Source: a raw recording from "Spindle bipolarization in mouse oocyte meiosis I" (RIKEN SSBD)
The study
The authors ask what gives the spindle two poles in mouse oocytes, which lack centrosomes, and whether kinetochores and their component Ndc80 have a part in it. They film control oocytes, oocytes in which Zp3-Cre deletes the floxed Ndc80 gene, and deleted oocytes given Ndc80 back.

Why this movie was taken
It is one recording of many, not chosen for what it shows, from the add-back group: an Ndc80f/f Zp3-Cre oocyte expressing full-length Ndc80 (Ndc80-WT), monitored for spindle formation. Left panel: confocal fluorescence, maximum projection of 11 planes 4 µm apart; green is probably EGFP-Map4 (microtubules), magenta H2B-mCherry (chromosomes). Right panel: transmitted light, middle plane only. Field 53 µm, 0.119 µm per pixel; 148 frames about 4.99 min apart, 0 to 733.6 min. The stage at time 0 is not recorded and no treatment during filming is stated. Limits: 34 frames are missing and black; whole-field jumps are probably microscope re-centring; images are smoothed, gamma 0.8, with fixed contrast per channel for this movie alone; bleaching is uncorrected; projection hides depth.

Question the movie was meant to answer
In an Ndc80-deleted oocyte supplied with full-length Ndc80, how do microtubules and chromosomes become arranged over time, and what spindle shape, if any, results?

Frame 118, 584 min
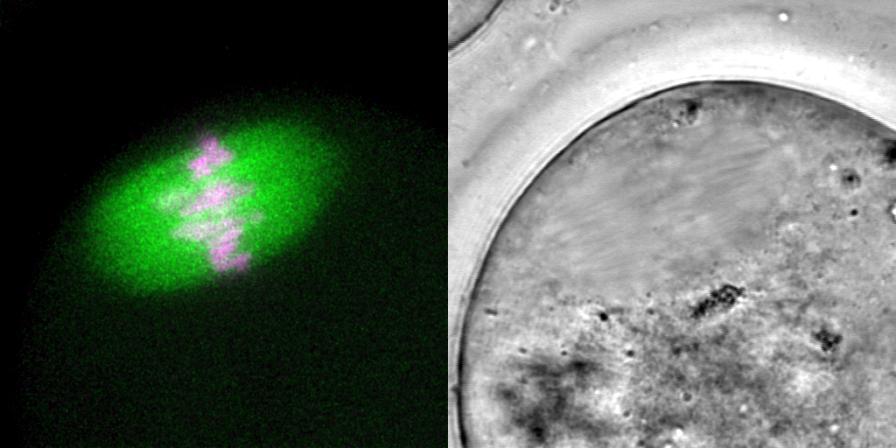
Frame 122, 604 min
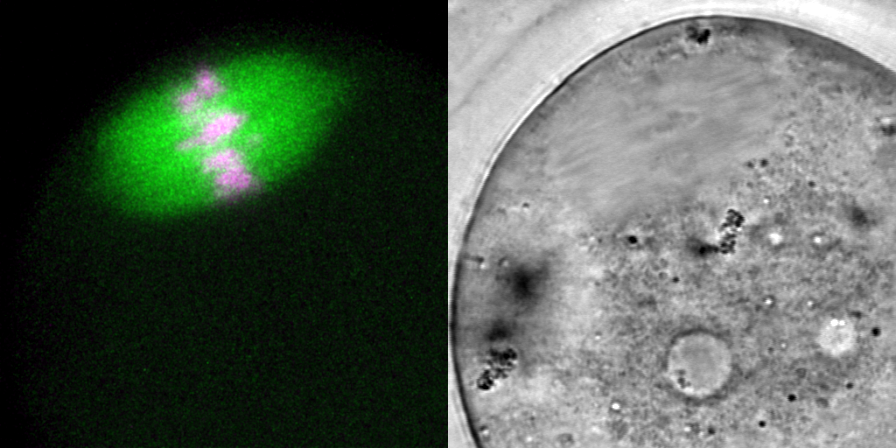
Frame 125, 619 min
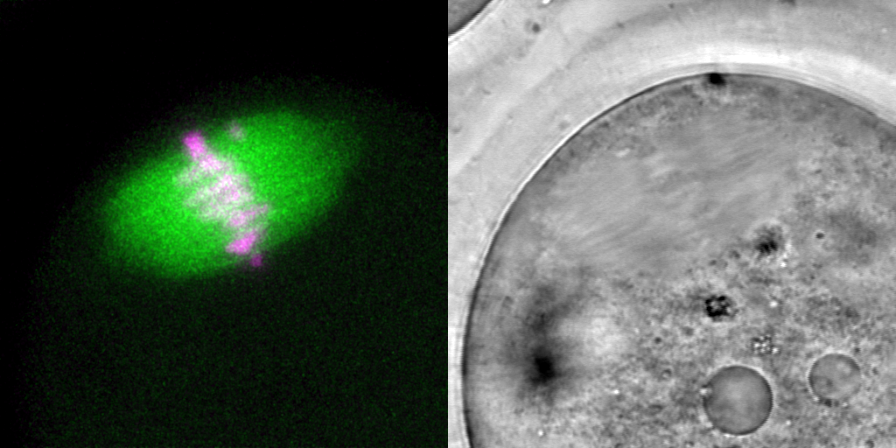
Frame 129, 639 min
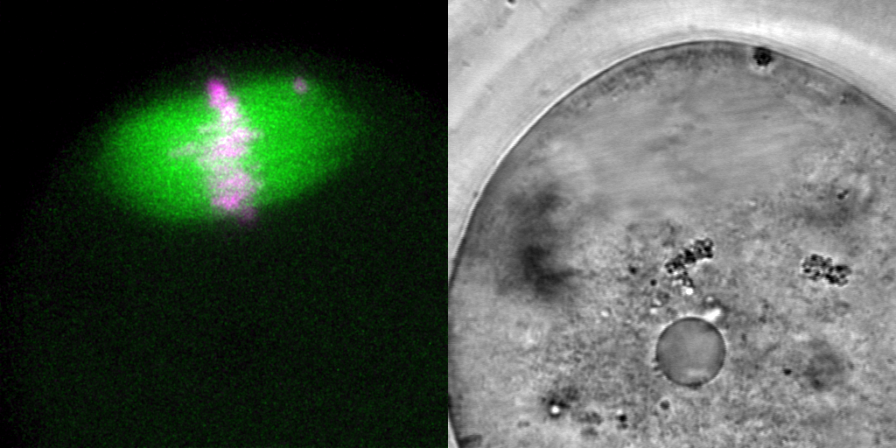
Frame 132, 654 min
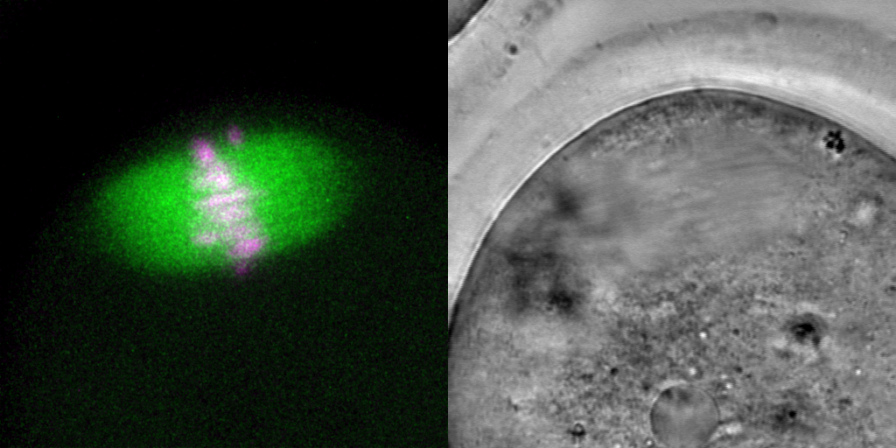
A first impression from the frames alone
Isolated chromosome persists far from the spindle without a detectable microtubule array. Seen: an outlier is followed away from the spindle to 564 min, then lost. From 644 min a compact H2B-mCherry body, two-lobed at 689 min, recurs 32-38 µm away with no EGFP-Map4 array around it. The outlier at 60 min also has none. Known: chromatin can drive microtubule assembly through Ran-GTP. Inference: one bivalent may be below the chromatin threshold for assembly, or the spindle may have used up nucleating factors and MTOCs. The 80 min gap leaves identity unproven.

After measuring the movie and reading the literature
A stray chromosome gathers no visible microtubules
In one mouse egg cell given back a chromosome-attachment protein, a small stray chromosome lay up to 38 µm from the spindle with no microtubules detected around it at any of 19 sharp time points, and many, but not all, strays in cells lacking the protein looked the same.

What is not tested comes first. No kinetochore, organizing-centre or Ran marker exists in these movies, and chromatin dose was not varied. The cause of the bare state therefore stays open, and the add-back result is one body in one oocyte.

What is seen is sound. A small chromatin body leaves the chromosome mass within about 40 minutes of the start, is 29 µm from the spindle centre at 564 min, is unseen for 80 minutes, and then recurs at 32-38 µm to the end. Similar red signal before and after the gap makes one object likely but not certain. It has about half the H2B signal of a typical chromosome, so it may be the smallest bivalent or a univalent.

No microtubule array is detected around it: 0 of 19 in-focus measurements exceed matched cytoplasm by 2 sd, and the late mean is 0.00 +/- 0.27 against a spindle near 125. The same disc scores 9-50 on small green foci early in this movie. Slightly positive early means disappear with a local ring, as spindle haze would.

Could the processing have made this? Maximum projection, 4 µm planes, smoothing and gamma cannot create the chromatin body, but they can hide a few weak microtubules. Distances are projected, so they are lower bounds. Missing frames and the moving field explain part of the gap.

The other movies agree only in part. The control has 0 such bodies in 69 frames before anaphase. In the Ndc80-deleted movies 65 of 88, 77 of 97 and, for the fused pair, 417 of 427 measurements are not raised, but 23, 20 and 10 are. Some raised cases are displaced chromatin with green tails, apparently outside the oocyte or in a polar body. Stray mass correlates with green in one movie but not in two others, so a mass threshold is neither supported nor excluded.

A plain account fits best. Mouse meiosis I spindles start from organizing centres and form even when Ran-GTP is altered, so a chromosome excluded early without such a centre could well stay bare. DNA beads build spindles in MII eggs, a different stage. The source paper reports misalignment, and the passages read do not discuss bare strays.

No anaphase is seen here by 734 min, whereas the control is in anaphase by about frames 103-110; a checkpoint delay from the stray is inference from one cell. A useful next test is whole-oocyte imaging with kinetochore and organizing-centre markers, comparing strays of different mass at equal distance.

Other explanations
1. Chromatin-mass threshold, 0.15. The proper dose test could not be run. A weak substitute, stray H2B signal against green, is split: positive in other5 (rho 0.31 local, p=0.002; 0.40 matched), absent in other3 (rho 0.04, p=0.68) and in the fused pair (rho -0.04, p=0.45). Bodies are measured repeatedly, so these p values are too small; clumped chromatin and spindle haze may drive other5. 
2. Nucleators used up by the main spindle, 0.1. Compatible; nothing here tests it. 
3. Weak microtubules present but hidden, 0.15. The mean excess plus two standard errors is about 0.5% of spindle brightness over a 2.4 µm disc, but projection could hide single fibres. 
4. Not DNA, 0.03. Against: origin in the chromosome mass, steady red signal, two lobes. A different chromosome after the gap is possible and would leave the bare-body result unchanged.

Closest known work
Nearest: PMC7253481 (opened, passages). Same data; reports misaligned chromosomes when Ndc80 function is missing. Left as new: a measured absence of green at one far stray in an add-back oocyte, and the same measure on strays in deleted oocytes. 
PMC2556383 (opened, passages): mouse meiosis I spindles start from MTOCs and form when Ran-GTP is altered; no isolated chromosome studied there in the passages read. 
PMC2664963 and PMC3179692 (opened, passages): DNA beads induce spindles in MII mouse eggs; 23 of 49 cortically injected eggs had a cap but no spindle. MII and beads, not a meiosis I chromosome. 
PMC4507009 (opened, passages): univalents tracked in meiosis I of aged oocytes; about segregation. 
PMC3246454 (not opened, abstract only): RCC1 beads induce spindles in frog extract.

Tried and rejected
Faint early array: ring excess 0.89 +/- 0.18 not adopted, since late frames give 0.03 and the local-ring measure gives -0.07 +/- 0.15. 
Mass threshold: stray mass against green tested, with split results. 
First outlier script overran the output limit; replaced by the matched-disc test. 
Detector in a check merged chromatin masses in the control; replaced by a size-limited one. 
My earlier wording that the deleted movies' strays were simply bare was narrowed, as their mean green is above background. 
Four literature searches found no direct match.

